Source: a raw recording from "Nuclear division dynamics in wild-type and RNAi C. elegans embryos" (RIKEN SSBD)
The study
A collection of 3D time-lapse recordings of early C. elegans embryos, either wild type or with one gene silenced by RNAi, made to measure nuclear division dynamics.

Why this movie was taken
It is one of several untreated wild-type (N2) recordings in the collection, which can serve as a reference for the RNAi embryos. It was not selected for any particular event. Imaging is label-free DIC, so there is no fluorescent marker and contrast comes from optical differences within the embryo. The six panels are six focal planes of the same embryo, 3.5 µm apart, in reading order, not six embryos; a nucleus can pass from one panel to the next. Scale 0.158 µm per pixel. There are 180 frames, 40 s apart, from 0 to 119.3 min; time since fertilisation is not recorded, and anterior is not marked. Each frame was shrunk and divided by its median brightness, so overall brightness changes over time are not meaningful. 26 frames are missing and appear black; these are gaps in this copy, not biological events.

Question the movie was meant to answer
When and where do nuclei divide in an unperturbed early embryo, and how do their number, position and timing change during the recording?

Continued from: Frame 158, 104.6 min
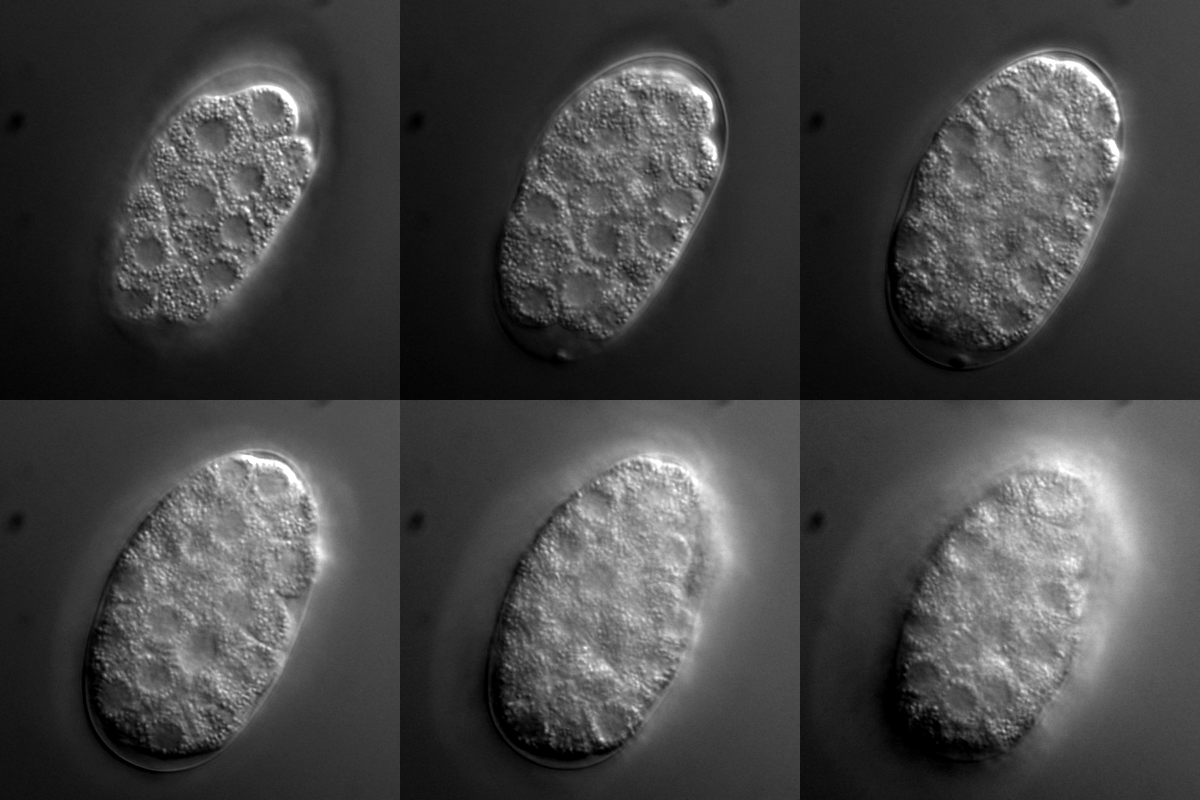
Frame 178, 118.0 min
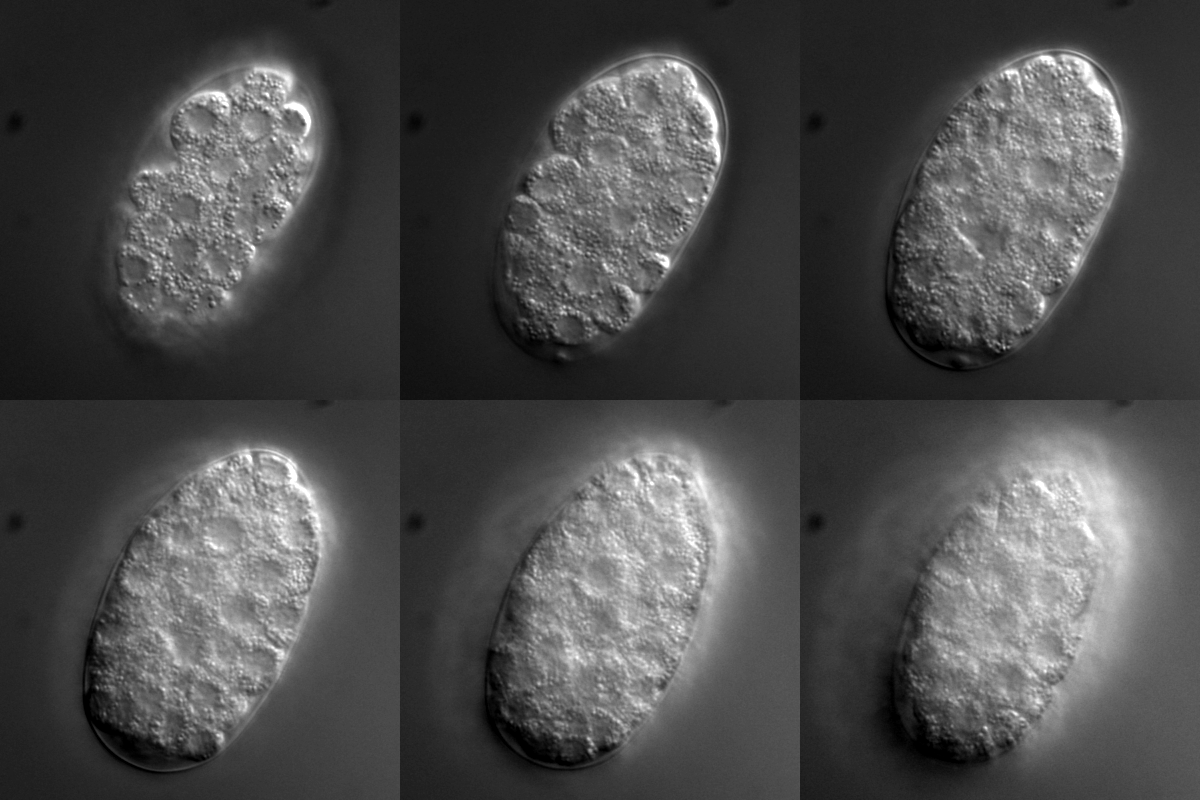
The AB descendants divide in another near-synchronous wave, probably their sixth since the AB founder, which would give about 64 AB cells and an embryo of roughly 80–100. Many shallow nuclei blur by 109.3 min while large ones persist in the third plane. Most crisp nuclei in the middle planes are gone by 113.3 min, and smaller nuclei crowd the shallow plane by 116.0–118.0 min. Successive AB waves near 32, 47, 63, 86 and now about 112 min confirm steadily lengthening cycles.

A deep dorsal cleft opens by 111.3 min between rounded cells, probably from mitotic tension. It remains at 118.0 min, when the posterior-side cell holds a clear nucleus, so relaxation lags there. In the deepest plane, a sharply bounded posterior cell shrinks from view between 109.3 and 113.3 min, by division or displacement. Rounded ventral cells in the anterior half of the second plane, with notches between them from 116.0 min, may be late dividers.

The mid-ventral recess stays closed, consistent with E-lineage cells remaining inside, although their nuclei cannot be picked out individually.

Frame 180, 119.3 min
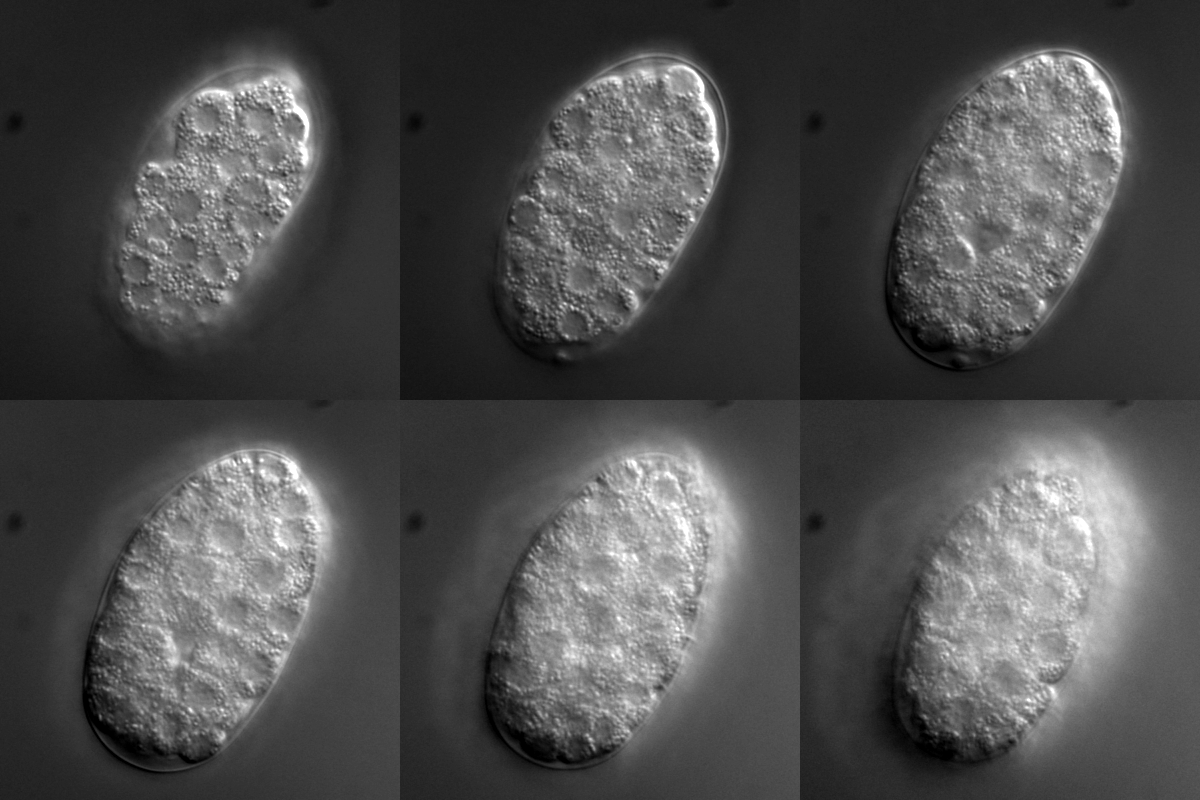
The shallow AB descendants are leaving their sixth division wave and rebuilding interphase nuclei. Between 118.0 and 119.3 min, smooth, well-outlined nuclei become more evident across the first plane, probably as nuclear import resumes. The dorsal cleft grows shallower as its posterior-side cell flattens, and the notches between the rounded anterior-ventral cells largely disappear from the second plane. Falling mitotic tension and renewed adhesion would explain both, supporting the late-divider reading of the ventral cells.

Other cells are out of step. In the deepest plane, a posterior-ventral cell becomes sharply outlined by 118.6 min and bulges beside its neighbours, while a notch opens farther anterior along the same flank. This could be local mitotic rounding, possibly in MS descendants, but no division is resolved. In the third plane, a small rounded profile appears inside the embryo; it could be an interior cell rounding up or a fluid gap between cells.

The recording ends with nuclei still cycling on several clocks and the ventral surface closed where the E daughters sank inward.

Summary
The *C. elegans* zygote divides its cytoplasm without growing, and unequal divisions create lineages on different clocks. The two pronuclei broke down by about 2 min, and an asymmetric cleavage had made a larger AB and smaller P1 by 7.3 min. AB entered mitosis at about 16–17 min and cleaved just before P1 (18.7–21.3 min). The four-cell embryo rebuilt its nuclei, and AB cells, EMS and P2 divided in that order (about 30–41 min), giving eight cells. Later AB waves centred near 47, 63, 86 and 112 min, while the other lineages divided out of step. From about 76 min the two E daughters sank from the ventral surface and neighbours closed over the gap, so gastrulation probably began at about 26 cells. Each round shows nuclear loss, cell rounding, cleavage, then smaller nuclei that swell again. Work elsewhere attributes the unequal sizes and timing to PAR polarity, mitotic activators and checkpoint signalling, and the later cell fates to contact signals such as Notch and Wnt. This unlabelled recording shows the resulting geometry and timing, not those molecules. By 119.3 min the embryo probably held 80–100 cells.

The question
The movie answers this well up to about two dozen cells: the zygote (2–7.3 min), AB then P1 (16–21.3 min), ABa and ABp (29–34 min), EMS (34–36 min), P2 (37–41 min), four AB cells together (43–48 min), MS (about 53 min), E (54 min), C (55–60 min), eight AB cells (61–65 min) and P3 (about 64 min). AB nuclei lead, and their waves spread from about 13 min apart to about 26 min. After that, AB waves remain recognisable (83–89 and 109–118 min). Divisions of the MS daughters (71–76 min), C daughters (80–82 min) and E daughters (from 90–94 min) can be placed by following nuclei, with less certainty. Exact late counts are not possible, because planes blur, cells overlap in depth and frames are missing. One embryo also cannot give normal variation.

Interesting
1. At 34.0 min the shallower daughters of ABa and ABp both lie further anterior. This fits the chiral skew that sets left–right asymmetry (PMC7394549); confidence is fairly high, though anterior was inferred. Labelled nuclei and myosin in several embryos, with perturbed cortical flow, would test it.

2. Surface clefts open beside rounded cells during divisions and then close (58, 86–87 and 111–119 min). Mitotic tension may briefly outcompete adhesion. The association is moderately certain; the mechanism is a guess. Imaging myosin and HMR-1 cadherin with a histone marker, and reducing each, would test it.

3. The nuclei of Ea and Ep, followed since E divided, each move about 5 µm away from the ventral surface between about 76 and 93 min, before they are lost at 90–95 min. A small cell, probably P4, comes to lie over Ep, and the ventral recess fills by 104.6 min. Gastrulation is the likeliest explanation, with fairly high confidence, although dividing neighbours also reshape the surface. The E daughters kept their nuclei for almost twice as long as the MS daughters, matching their known long cycle (PMC4152275). An *end-1* reporter with membrane and myosin markers would test the identity and show whether apical constriction or spreading neighbours does more of the work.

